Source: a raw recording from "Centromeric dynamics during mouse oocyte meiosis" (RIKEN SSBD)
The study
Confocal time-lapses of mouse oocytes in meiosis, on SUMO, PIAS ligases, Sgo2 and PP2A at centromeres, and on centromeric cohesion.

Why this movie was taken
It is one of several recordings of oocytes expressing dominant-negative PIAS tethered to kinetochores through CENP-C and a fragment of Rec8, a meiotic cohesin subunit. Here the fragment is, by its name, cleavable (Rec8f); companion movies use a version that is, by its name, non-cleavable (Rec8f(nc)), apparently for comparison. Left panel: fluorescence, a maximum projection of 10 planes 2.6 µm apart; green is mNeonGreen on the fusion, magenta is H2B-mCherry (chromosomes). Right panel: transmitted light, middle plane only. Field 30 µm, 0.119 µm per pixel. 161 frames, about 5.86 min apart, from 0 to 937.1 min; 5 missing frames are black. The stage at the first frame is not recorded, and no stimulus time is given. Jumps of the whole field are probably the microscope re-centring. Images are smoothed, gamma 0.8, with one fixed contrast per channel, so a weak channel can show mostly background. Bleaching is uncorrected. The recording was not chosen for what it shows and may be uneventful.

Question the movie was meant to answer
Where is the tethered fusion over time, and how do the chromosomes behave in an oocyte expressing it?

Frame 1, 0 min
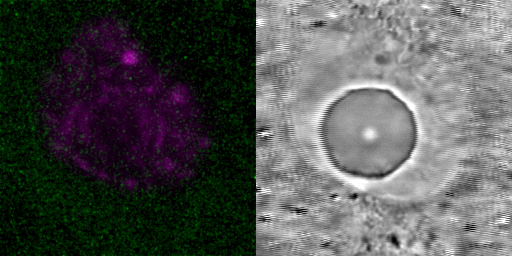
The oocyte is still in prophase I arrest, with its germinal vesicle intact: the middle plane shows a nucleolus about 11 µm across inside a smooth, organelle-poor nucleus, set in granular cytoplasm. H2B-mCherry marks diffuse chromatin throughout that nucleus, with brighter clumps, probably pericentromeric heterochromatin, near its edge and faint arcs around the nucleolus, which excludes the histone. No individual bivalents have condensed yet.

In mouse oocytes generally, falling cAMP lets CDK1 activate; the envelope breaks down, the nucleolus disperses, and bivalents condense and congress on a spindle that organises without centrioles. Once the checkpoint is satisfied, APC/C frees separase, which cleaves Rec8 on chromosome arms so homologues part and a polar body forms. Sgo2 recruits PP2A to keep centromeric Rec8 dephosphorylated and uncut, holding sister chromatids together until meiosis II.

The experiment places dominant-negative PIAS at kinetochores through CENP-C, to interfere with local SUMO ligase function. The Rec8 fragment presumably lets separase cut the fusion, so loss of mNeonGreen from kinetochores could report cleavage there. For now mNeonGreen shows no centromeric foci above background noise; the fusion may be scarce, still being translated, or too dispersed to detect.

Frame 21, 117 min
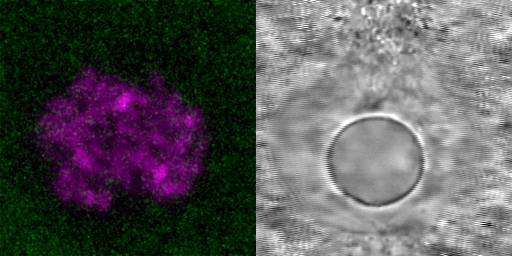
The oocyte is probably approaching germinal vesicle breakdown. Its chromatin, still diffuse at the start, has gathered into coarse, separate clumps, and between 100 and 117 min its territory drew in from roughly 23 to 20 µm across and became lobed. Bivalents are not yet resolvable. H2B-mCherry brightened throughout: compaction concentrates the histone, but newly translated H2B probably adds to it.

The nucleolus persists at about 11 µm, so it has not begun to disperse. A vacuole inside it, probably the small central spot at 0 min, grew from about 3 µm at 41 min to 5 µm at 100 min, moved to the edge and was gone by 117 min. It may have emptied into the nucleoplasm, though it could have left the focal plane. The nucleolar outline, faceted earlier, is now rounder, perhaps because condensing chromatin has detached from it.

The faint nuclear margin makes envelope breakdown uncertain. mNeonGreen still forms no distinct centromeric foci.

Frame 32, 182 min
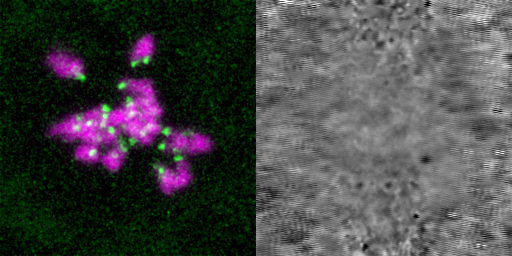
The oocyte has resumed meiosis and entered prometaphase I. Its nuclear outline was gone by 123 min, so germinal vesicle breakdown falls between 117 and 123 min. The nucleolus outlasted it briefly: a rounded remnant shrank from about 11 to 6.5 µm across by 123 min and was absent at 129 min, so it probably dissolved once cytoplasm reached it, although part could have left the focal plane. Chromatin meanwhile collapsed from about 20 to 15 µm across, then resolved into lobes that are probably bivalents, some still overlapping.

The fusion now loads at centromeres: mNeonGreen foci are absent at 123 min, faint at 129 min and bright by 141 min. Envelope breakdown may have let cytoplasmic fusion reach CENP-C sites, though continuing translation or cell-cycle-regulated binding could contribute. Their persistence fits separase still being inactive.

From 152 min the chromosomes spread again, to about 20 µm, and two bodies separated by 170 min. Foci cap their inward ends, as expected for telocentric mouse chromosomes. In mouse oocytes generally, a central microtubule mass pushes bivalents outward; that probably operates here, although no spindle is visible. One isolated body carries two foci at the same end, so it is probably not yet bioriented.

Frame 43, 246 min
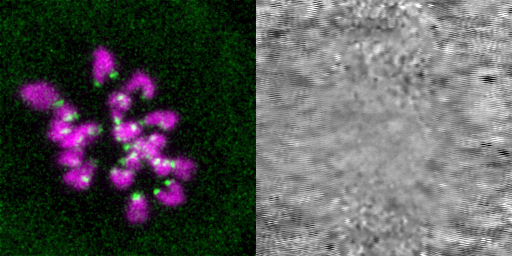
The oocyte is still in prometaphase I, and its chromosomes are now separating into individual bivalents. The crowded central mass split into two groups at about 205 min, then loosened into discrete rods, rings and hooks, leaving a chromatin-free gap. The whole set widened only slightly, to about 21 µm, so continued condensation probably did much of the work, helped by microtubules pushing or sliding bivalents apart. The gap could hold part of a forming spindle, but no spindle is visible.

One bivalent freed from the central mass is arched by 217–223 min, with a fusion focus at or near each inward tip. That fits homologues held by a distal chiasma while both centromeres face inward. A peripheral body that opened into a V at 223–234 min was a different case: by 240 min it had parted into two bodies with their own foci, so it was probably two bivalents lying side by side. The isolated outer body still has its two foci at the same end, so biorientation there remains unlikely. No metaphase plate has formed, though a projection could disguise a tilted belt of chromosomes.

The mNeonGreen foci persist at centromeres without clear loss, consistent with the fusion remaining uncut.

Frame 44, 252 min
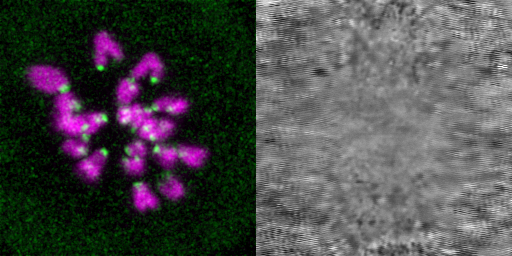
The oocyte remains in prometaphase I, and its bivalents are still reorienting individually rather than congressing to a plate. A bivalent at the edge of the set, a compact oval with two fusion foci near its inner end at 246 min, has opened into a V. Its arms now diverge from a joined outer end, as expected if a distal chiasma links homologues whose centromeres are being drawn apart, though rotation into view could also expose a V already there. Only one arm keeps a bright focus, while a neighbouring hook's focus has brightened. With planes 2.6 µm apart, such flicker probably reflects centromeres moving between planes, not cleavage of the fusion.

Elsewhere, a bivalent bordering the central gap now points a focus-bearing tip into it. This arrangement, centromeres inward and arms outward, resembles the prometaphase belt known from mouse oocytes, in which chromosomes ring the young spindle; no spindle is visible here. The set moved together by 1–2 µm, through drift or re-centring, and its width is nearly unchanged.

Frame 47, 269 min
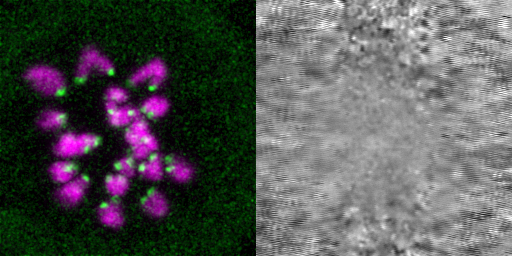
The oocyte is still in prometaphase I, with its bivalents sorting into a looser ring around the chromatin-free gap. The crowded group on one side of the gap has come apart into four largely distinct bodies, several with fusion foci turned inward. Across the set, about 17 or 18 bodies are now distinguishable, close to the 20 bivalents of a mouse oocyte. The gap widened locally while the set stayed about 20–22 µm across, so chromosomes rearranged rather than the whole array expanding. Microtubules in the gap probably push arms outward and draw kinetochores in, forming a prometaphase belt, though no spindle is visible.

The newly opened V spread its tips from about 2.7 to nearly 4 µm apart, and both now carry foci. This strengthens the reading of chiasma-linked homologues being drawn apart. Its foci brightened alternately on the two arms, which supports movement between planes rather than cleavage of the fusion.

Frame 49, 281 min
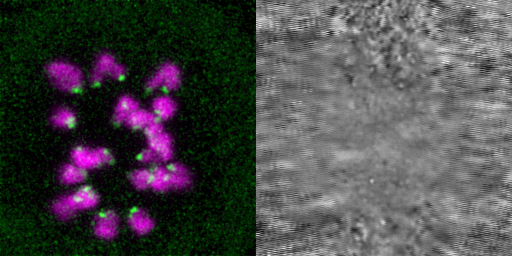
The oocyte remains in prometaphase I, and its chromosomes are clearing the central gap further rather than forming a plate. A bivalent that protruded into the gap at 269 min probably joined its neighbour at the edge, where the two now overlap with their fusion foci close together, so the gap runs on between the outer groups. Chromosomes at opposite ends of the set slid in opposite directions while the set narrowed from about 20 to 17 µm and lengthened by about 1 µm. A small rotation or reshaping of the belt by microtubules of the young spindle would explain this, though tilt in projection could contribute.

Both V-shaped bivalents drew their centromeres closer, the wider from nearly 4 to about 3 µm. I had read that spread as homologues being drawn apart; it was not sustained, so stable bipolar tension is unlikely, though tilt could mimic this. Fusion foci persist at the inward tips, with no sign of cleavage.

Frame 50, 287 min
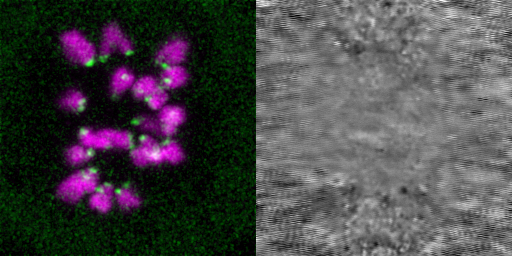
The oocyte is still in prometaphase I, and its bivalents are remodelling the belt one by one. The most telling change is in a rod bordering the gap: its end foci moved from about 4 to 5.6 µm apart, and its chromatin now nearly reaches the opposite group. This could be a bivalent stretched by pulling on opposite homologous centromeres, an early attempt at biorientation, but two bivalents sliding apart in projection would look similar. Either way, it interrupts the gap I had described as clearing.

The crowded chain across from it broke into separate bodies. The set and the surrounding cytoplasm shifted together by about 3 µm, through drift or re-centring. Relative to that shift, the two flanks slid about 1 µm in opposite directions and the set narrowed from about 17 to 15 µm. Rigid rotation in the plane does not fit, because the ends moved in the opposite sense; microtubule-driven reshaping or tilt fits better.

Fusion foci persist without clear loss, and the isolated outer bivalent keeps both at the same end.

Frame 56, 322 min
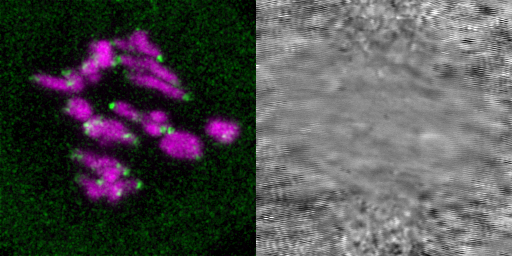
The oocyte is still in prometaphase I, but many bivalents now appear to be biorienting along a shared axis. At 299 min most were compact. From 305 min, and clearly by 310 min, several stretched from about 3 µm to 6–7 µm and then lay nearly parallel, with fusion foci at outward-facing tips. This fits microtubules of an increasingly bipolar spindle pulling homologous centromeres apart while chiasmata and arm cohesion resist. The organelle-poor zone also shows faint streaks along roughly this axis, possibly spindle fibres. Faint joins and overlaps make some rod lengths uncertain, but the shared orientation supports the stretching I suspected at 287 min.

Alignment lags behind: the array lies broadly across this axis but is not a tight plate. One compact bivalent moved outward by 316 min and remains beyond the others, probably drawn toward one pole. The former outlier joined the crowd on the opposite side and can no longer be followed individually.

Fusion foci persist at stretched tips, showing no clear cleavage or homologue separation.

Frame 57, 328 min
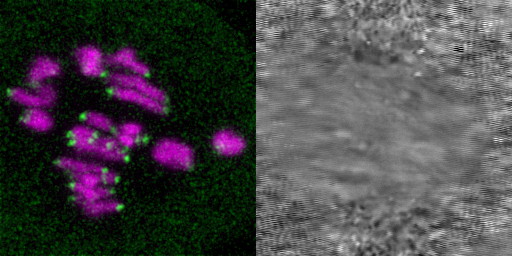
The oocyte is still in prometaphase I, and its bivalents are becoming more scattered along the probable spindle axis instead of gathering at its equator. The array lengthened from about 24 to 28 µm. After allowing for the shared shift of the set, the outlying compact bivalent moved about 3 µm farther out and the oval body behind it followed by about 1.5 µm. On the opposite side, two rounded bodies probably moved about 2 µm outward, opening space beside the central rods.

Kinetochore pulling toward each pole could produce this if these bivalents lack balanced attachments; spindle elongation may add to it. Their compact shapes suggest little tension, and another body carries two fusion foci together at one end. The central rods, by contrast, remain parallel and stretched. One spans about 7 µm with foci now visible at both tips, supporting biorientation there.

Anaphase is unlikely, since the rods have not divided and the outward-moving bodies are about the size of whole bivalents, although a few prematurely separated homologues cannot be excluded. The fusion persists at centromeres.

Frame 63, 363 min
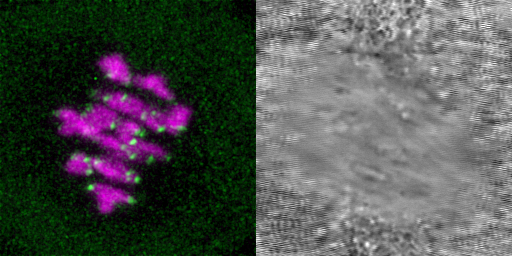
The oocyte is now in late prometaphase I, gathering its scattered bivalents into a broad equatorial band. Congression was fast: after 334 min outliers moved in from both sides, shrinking the set along the spindle axis from about 28 to 17 µm by 351 min, then only to about 16 µm. The large oval body merged with the central crowd by 346 min. The farthest compact one reached the band's edge by 346–351 min but still lags there, so it may not yet be bioriented.

One bivalent from the opposite group stretched to nearly 6 µm by 340 min, with fusion foci at both tips while still off-centre, then moved inward. That fits biorientation driving alignment, though outliers that stayed compact may have been carried along neighbouring fibres or pushed by polar forces. Faint streaks in the organelle-poor zone lie parallel to the rods, strengthening the case for a bipolar spindle.

This reversal makes anaphase at 328 min still less likely. The fusion remains at centromeres, without clear loss.

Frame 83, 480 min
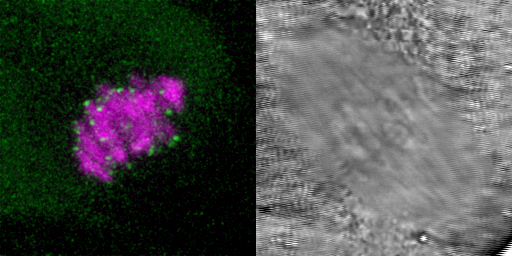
The oocyte has reached or is close to metaphase I: its bivalents now form one compact, broad plate, but alignment was interrupted before it settled. Soon after the band formed, one compact bivalent left again toward a pole, about 8–9 µm from the band's centre at 375 min, while a rod stretched out on the opposite side; both were back by 398 min. A second rounded body then moved out on the other pole-facing side at 428–434 min, rejoined by 445 min, protruded once more at 463–469 min, and the last gaps closed by 480 min. These reversals suggest attachments still being corrected. Chromatin shortened along the spindle axis from about 16 to 10 µm, and fusion foci now lie mostly along the plate's two pole-facing margins, strong evidence that most homologous centromeres have bioriented. One body at the plate's end still protrudes.

The rods and the fibre-like streaks turned together by roughly 20–25°, so the whole spindle probably rotated. The oocyte's edge entered the field beyond one pole by 480 min, nearly 20 µm from the plate's centre. In mouse oocytes actin moves the spindle to the cortex, ready for polar-body extrusion; that migration is probable here, though re-centring hides its path.

Foci have dimmed by roughly a quarter to a third, from bleaching, turnover or crowding. No homologues have separated, so separase activation is not evident.

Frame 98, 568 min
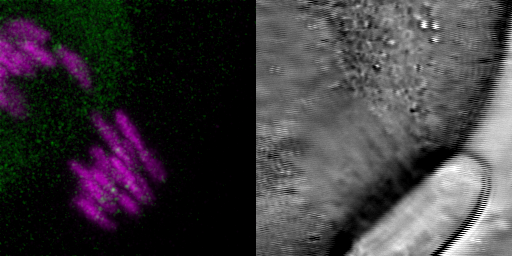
The oocyte has entered anaphase I. Its plate held from 480 through 551 min, with rods resolving along the spindle axis and fusion foci still at its pole-facing margins. By 562 min it had lengthened along the axis from about 11.5 to 15 µm without dividing, as if bivalents were being stretched or homologues were just starting to part. At 568 min H2B-mCherry marks two sets about 17 µm apart, one beside the cortex, the other deeper and partly out of view. Separase has probably cut arm cohesin, releasing the chiasmata. Chromosomes in the cortical set lie parallel as rods up to about 9 µm long, suggesting stretched or trailing arms, though end-to-end overlap is possible. One deep-set chromosome trails toward the midzone.

Foci kept dimming slowly through metaphase, which bleaching or turnover could explain. At anaphase they fell abruptly instead, losing roughly three quarters of their contrast between 562 and 568–574 min while H2B dimmed by about a quarter. Coinciding with segregation, this fits separase cleaving the Rec8f linker, though release of CENP-C sites could look similar and the changed depth of the sets accounts for part of it.

The cortex beside the chromosomes is flattened, with a clear, rounded compartment outside it; this could be an early polar-body protrusion or perivitelline space. Whether sister chromatids remain paired cannot be resolved.

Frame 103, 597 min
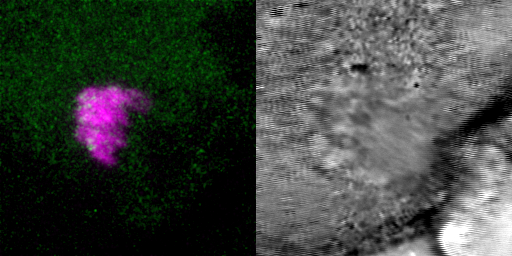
The oocyte is completing homologue segregation and extruding its first polar body. The two sets parted from about 17 µm to 21 µm by 574 min, 24 µm by 580 min and at least 26 µm by 586 min, when the cortical set was leaving view; elongation of the anaphase spindle probably drives this. From 574 min the cortical chromosomes overlap the clear compartment outside the flattened cortex, which favours a polar-body protrusion over perivitelline space, although chromatin is projected and transmitted light shows one plane. The boundary then roughens, perhaps as the cytokinetic furrow forms, but closure is not visible.

The retained set compacted from about 12 to 9 µm and H2B-mCherry brightened, while its trailing chromosome drew in at the edge. This suggests condensed chromosomes clustering for meiosis II, though tilt may contribute; no nucleus reforms. Faint streaks between this set and the cortex may be remaining midzone microtubules.

A few mNeonGreen foci lingered at the cortical set's leading edge at 574 min, so loss was incomplete; only faint specks remain on the retained set.

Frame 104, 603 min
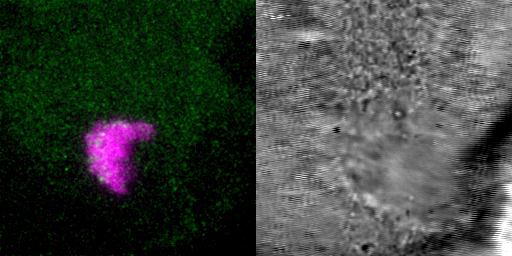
The oocyte keeps its retained chromosomes as one condensed cluster, and homologue segregation shows no further clear progress here. The cluster, the surrounding cytoplasm and the cortex shifted together by about 3–4 µm, probably through re-centring or drift, so the set's distance from the cortex changed little.

The set is still about 9 µm long, but it now forms a clearer crescent whose hollow side faces the midzone. One shoulder, faint at 597 min, shows stronger H2B-mCherry and still reaches toward the polar-body side. This fits centromeres leading toward the inner pole while some arms or peripheral chromosomes trail, though a small tilt could bring the same shoulder into better view. No nucleus reforms, as expected if the oocyte is passing directly toward meiosis II.

Weak mNeonGreen specks persist mostly along the pole-facing margin, so some fusion probably remains at centromeres. The midzone streaks are less distinct, but with one transmitted plane, spindle disassembly cannot be inferred. Polar-body closure remains unseen.

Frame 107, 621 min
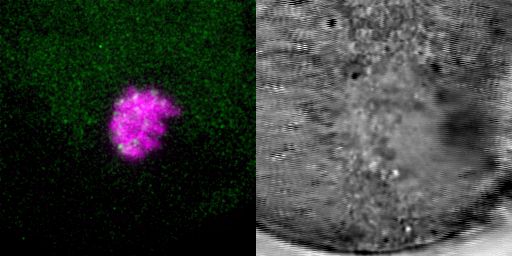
The oocyte is in the transition between the divisions: its retained chromosomes stay condensed, with no nucleus re-forming, while the cluster changes from a thin crescent into a broader mass. Its main body widened toward the midzone from about 5 to 7 µm, while its length stayed near 9 µm. The hollow filled progressively, the trailing shoulder shortened, and short lobes appeared on that side, probably chromosome arms or ends. Loss of the pulling geometry of anaphase, followed by rearrangement on an early meiosis II spindle, could explain this, but tilt in projection could too.

Weak mNeonGreen specks persist and now appear across the cluster as well as along the inner-pole margin. Residual uncleaved fusion fits; reloading of newly made fusion is possible, but the signal is too near noise to show an increase.

The organelle-poor zone beside the chromosomes remains, with faint streaks at 615 min that may be leftover midzone fibres. A diffuse dark region toward the polar-body side may mark the furrow out of focus, so closure remains unproven.

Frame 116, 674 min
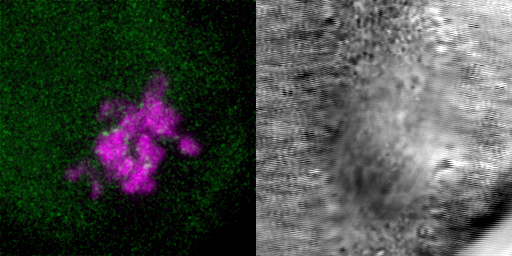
The oocyte is moving into prometaphase of meiosis II without re-forming a nucleus: its retained chromosomes have broken out of their cluster and are probably interacting with a new spindle. The cluster opened gradually from about 9 to 11 µm by 656 min around a small chromatin-free hole, then spread to about 15–16 µm by 668 min. Rods and small bodies now protrude or lie apart on several sides. Faint oblique streaks in the organelle-poor zone could be spindle fibres. Microtubules probably drive this scatter, resembling the prometaphase I belt.

Fusion foci roughly doubled in contrast while the cluster was compact, peaking at about 650 min, then fell back by 668 min as the chromosomes spread. Fresh fusion loading onto centromeres once separase is inhibited again should have persisted, so residual foci stacked together in projection explain this better, although brief loading cannot be excluded. The foci lie mostly around inner gaps and margins, as expected if centromeres face inward.

Two small bodies that left the set at 668 min each carry only about 2% of its H2B signal, whereas an average one of 20 dyads would hold about 5%. That suggests prematurely separated sister chromatids, though the smallest dyads could be nearly as faint and no paired foci are resolved. Polar-body closure remains unseen.

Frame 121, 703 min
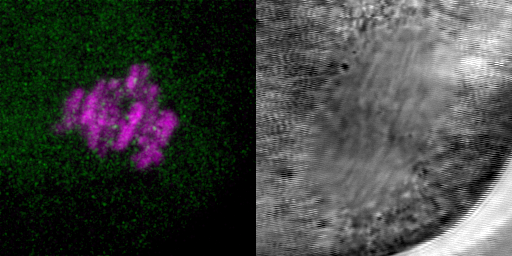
The oocyte has built a bipolar meiosis II spindle and is gathering its chromosomes toward the equator. Within one interval, by 679 min, the scattered rods and bodies lined up nearly parallel. From 685 min streaks along the same axis became clear in the organelle-poor zone, making spindle fibres much more convincing than at 674 min. Alignment came first and congression later: the lateral outliers joined the others between 691 and 703 min, and the set tightened from about 15 to 12 µm in overall axial extent. It is now a broad, ragged band, so late prometaphase II rather than a finished plate.

The spindle axis runs obliquely along the nearby oocyte edge, much as mature mouse MII spindles usually lie along the cortex.

Weak mNeonGreen specks lie mostly within the chromatin. That would fit dyads joined at central centromeres with arms pointing poleward, but signal near noise and projection prevent pairing sister centromeres. Recapture of the outliers shows they can engage the spindle; it does not prove they kept sister cohesion.

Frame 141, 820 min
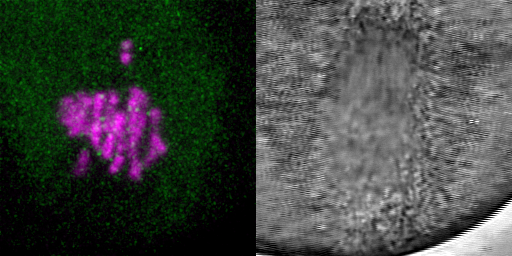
The oocyte holds a bipolar meiosis II spindle but has not settled its chromosomes into a stable plate, so the congression I saw at 703 min was not lasting. A small body stood apart toward one pole at 720 min; the set then regrouped, was most compact at about 756–761 min and became ragged again by 779 min. At 802 min small bodies lay on both pole-facing sides, one nearly 10 µm from the set's centre. By 820 min a two-lobed body sits apart toward the inner pole, while another lies near the opposite margin.

Such excursions and probable recapture suggest unstable or one-sided attachments. The outliers are small, each with about 2–4% of the set's H2B signal against about 5% for an average dyad, and mostly narrow rods about 1.6 µm wide. This favours single chromatids, which without a sister cannot form bipolar, tension-bearing attachments [PMC12436617], although small intact dyads with faulty kinetochores remain possible. The two lobes could be sisters or chromosome arms.

Weak mNeonGreen foci persist within the chromatin, and the main set has not divided, so anaphase II is unlikely. The spindle now points toward the visible cortex, weakening my cortex-parallel reading.

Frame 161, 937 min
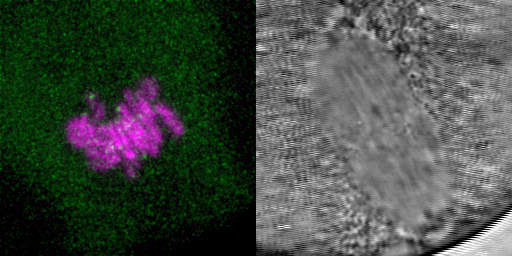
The oocyte remains in meiosis II with a bipolar spindle that still cannot hold its chromosomes in a plate. Small bodies left toward both poles in turn and probably rejoined: the set regrouped by 838 min, two rods lay end to end on the cortical side at 855 min, a rod stood off on the inner side at 896 min, a body was about 10 µm out on the cortical side at 908 min, and bodies lay on both sides at 920 min. The set was tightest, about 10 µm along the spindle axis, at 873 min. By 937 min most had rejoined, but the band is still ragged.

Repeated excursions in both directions without net division argue against anaphase II. Outliers isolated singly still carry only about 3–5% of the set's H2B signal, at or below an average dyad's share, and remain narrow, so many are probably single chromatids after lost centromeric cohesion. The two rods at 855 min moved to the same side and could be separated sisters, but pairing cannot be proven.

The spindle and rods rotated together by roughly 25–30°, and one end of the organelle-poor zone now nearly reaches the cortex, supporting a pole-to-cortex orientation. Weak mNeonGreen foci persist, one near a poleward-pointing tip, so some fusion remains at centromeres. Without a control in this movie, the instability cannot be attributed to the fusion.

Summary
Mouse oocytes halve their chromosomes by cutting cohesin in two steps. Arm cohesion and chiasmata hold homologues together until anaphase I, and protected centromeric cohesion should hold sisters until anaphase II. This oocyte began in prophase I arrest, lost its nuclear outline by 123 min and its shrinking nucleolus by 129 min. Its chromatin collapsed and then resolved into bivalents, which formed a loose ring with centromeres mostly inward (about 269 min). From 305 min many stretched along a shared axis, as expected for biorientation. Several scattered toward the poles at 328 min and congressed by 351 min; single bivalents left again at 375 and 428–434 min before a compact plate formed by 480 min.

The plate held through 551 min and lengthened at 562 min. By 568 min homologues had separated, and one set probably entered a polar body, although closure was never seen. The retained chromosomes stayed condensed without a nucleus, scattered by 668 min and aligned on a meiosis II spindle from 679 min. To 937 min they repeatedly left and rejoined a ragged band, with no sign of anaphase II.

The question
The movie answers this partly. Location is fairly clear: the fusion formed no detectable foci through 123 min, appeared faintly at centromeres by 129 min and brightly by 141 min, and stayed there through meiosis I, dimming slowly to about half by 551 min. That slow dimming also occurs in an oocyte with the non-cleavable fusion, so it probably reflects bleaching or turnover. Foci then lost about three quarters of their contrast between 562 and 568–574 min, as homologues separated. In one non-cleavable companion they stayed distinct through anaphase I, which supports separase cleavage, though depth changes contributed and loss of CENP-C binding remains possible. Weak foci persisted.

Chromosome behaviour is visible: homologues segregated, but the meiosis II plate was unstable (720, 802, 820, 908, 920 min). Foci could not be paired, but the small H2B content of the outliers suggests that some sisters had separated. The instability cannot be attributed to the fusion: another oocyte with the same cleavable fusion formed a compact meiosis II plate, one with the non-cleavable fusion also scattered small bodies, and no oocyte without a fusion was compared.

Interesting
1. Small bodies repeatedly left the meiosis II band toward both poles and returned (709–937 min). They held about 2–5% of the set's H2B signal (median 3.5%), against 5% for an average dyad and 6.5% for isolated bivalents in meiosis I. Single chromatids lacking centromeric cohesion are therefore likely, but small dyads and projection errors leave this uncertain. Chromosome spreads with centromere staining, compared with fusion-free and Rec8f(nc) oocytes, would count paired and single sisters.

2. Fusion foci did not vanish completely at anaphase I. They roughly doubled in contrast as the retained chromosomes packed together, peaking at about 650 min, then faded by 668 min as these spread. Stacking of residual, uncleaved fusion explains this better than reloading, because new fusion should have stayed. Photoconverting the fusion before anaphase, or blocking translation afterwards, would separate old from new.

3. A nucleolar vacuole grew from about 3 to 5 µm (41–100 min), reached the edge and was gone by 117 min, shortly before envelope breakdown. It may release nucleolar contents as an early step of meiotic resumption. The growth is clear, but emptying is uncertain because only one transmitted plane was recorded. Three-dimensional imaging of a nucleolar marker, with and without CDK1 inhibition, would test this.

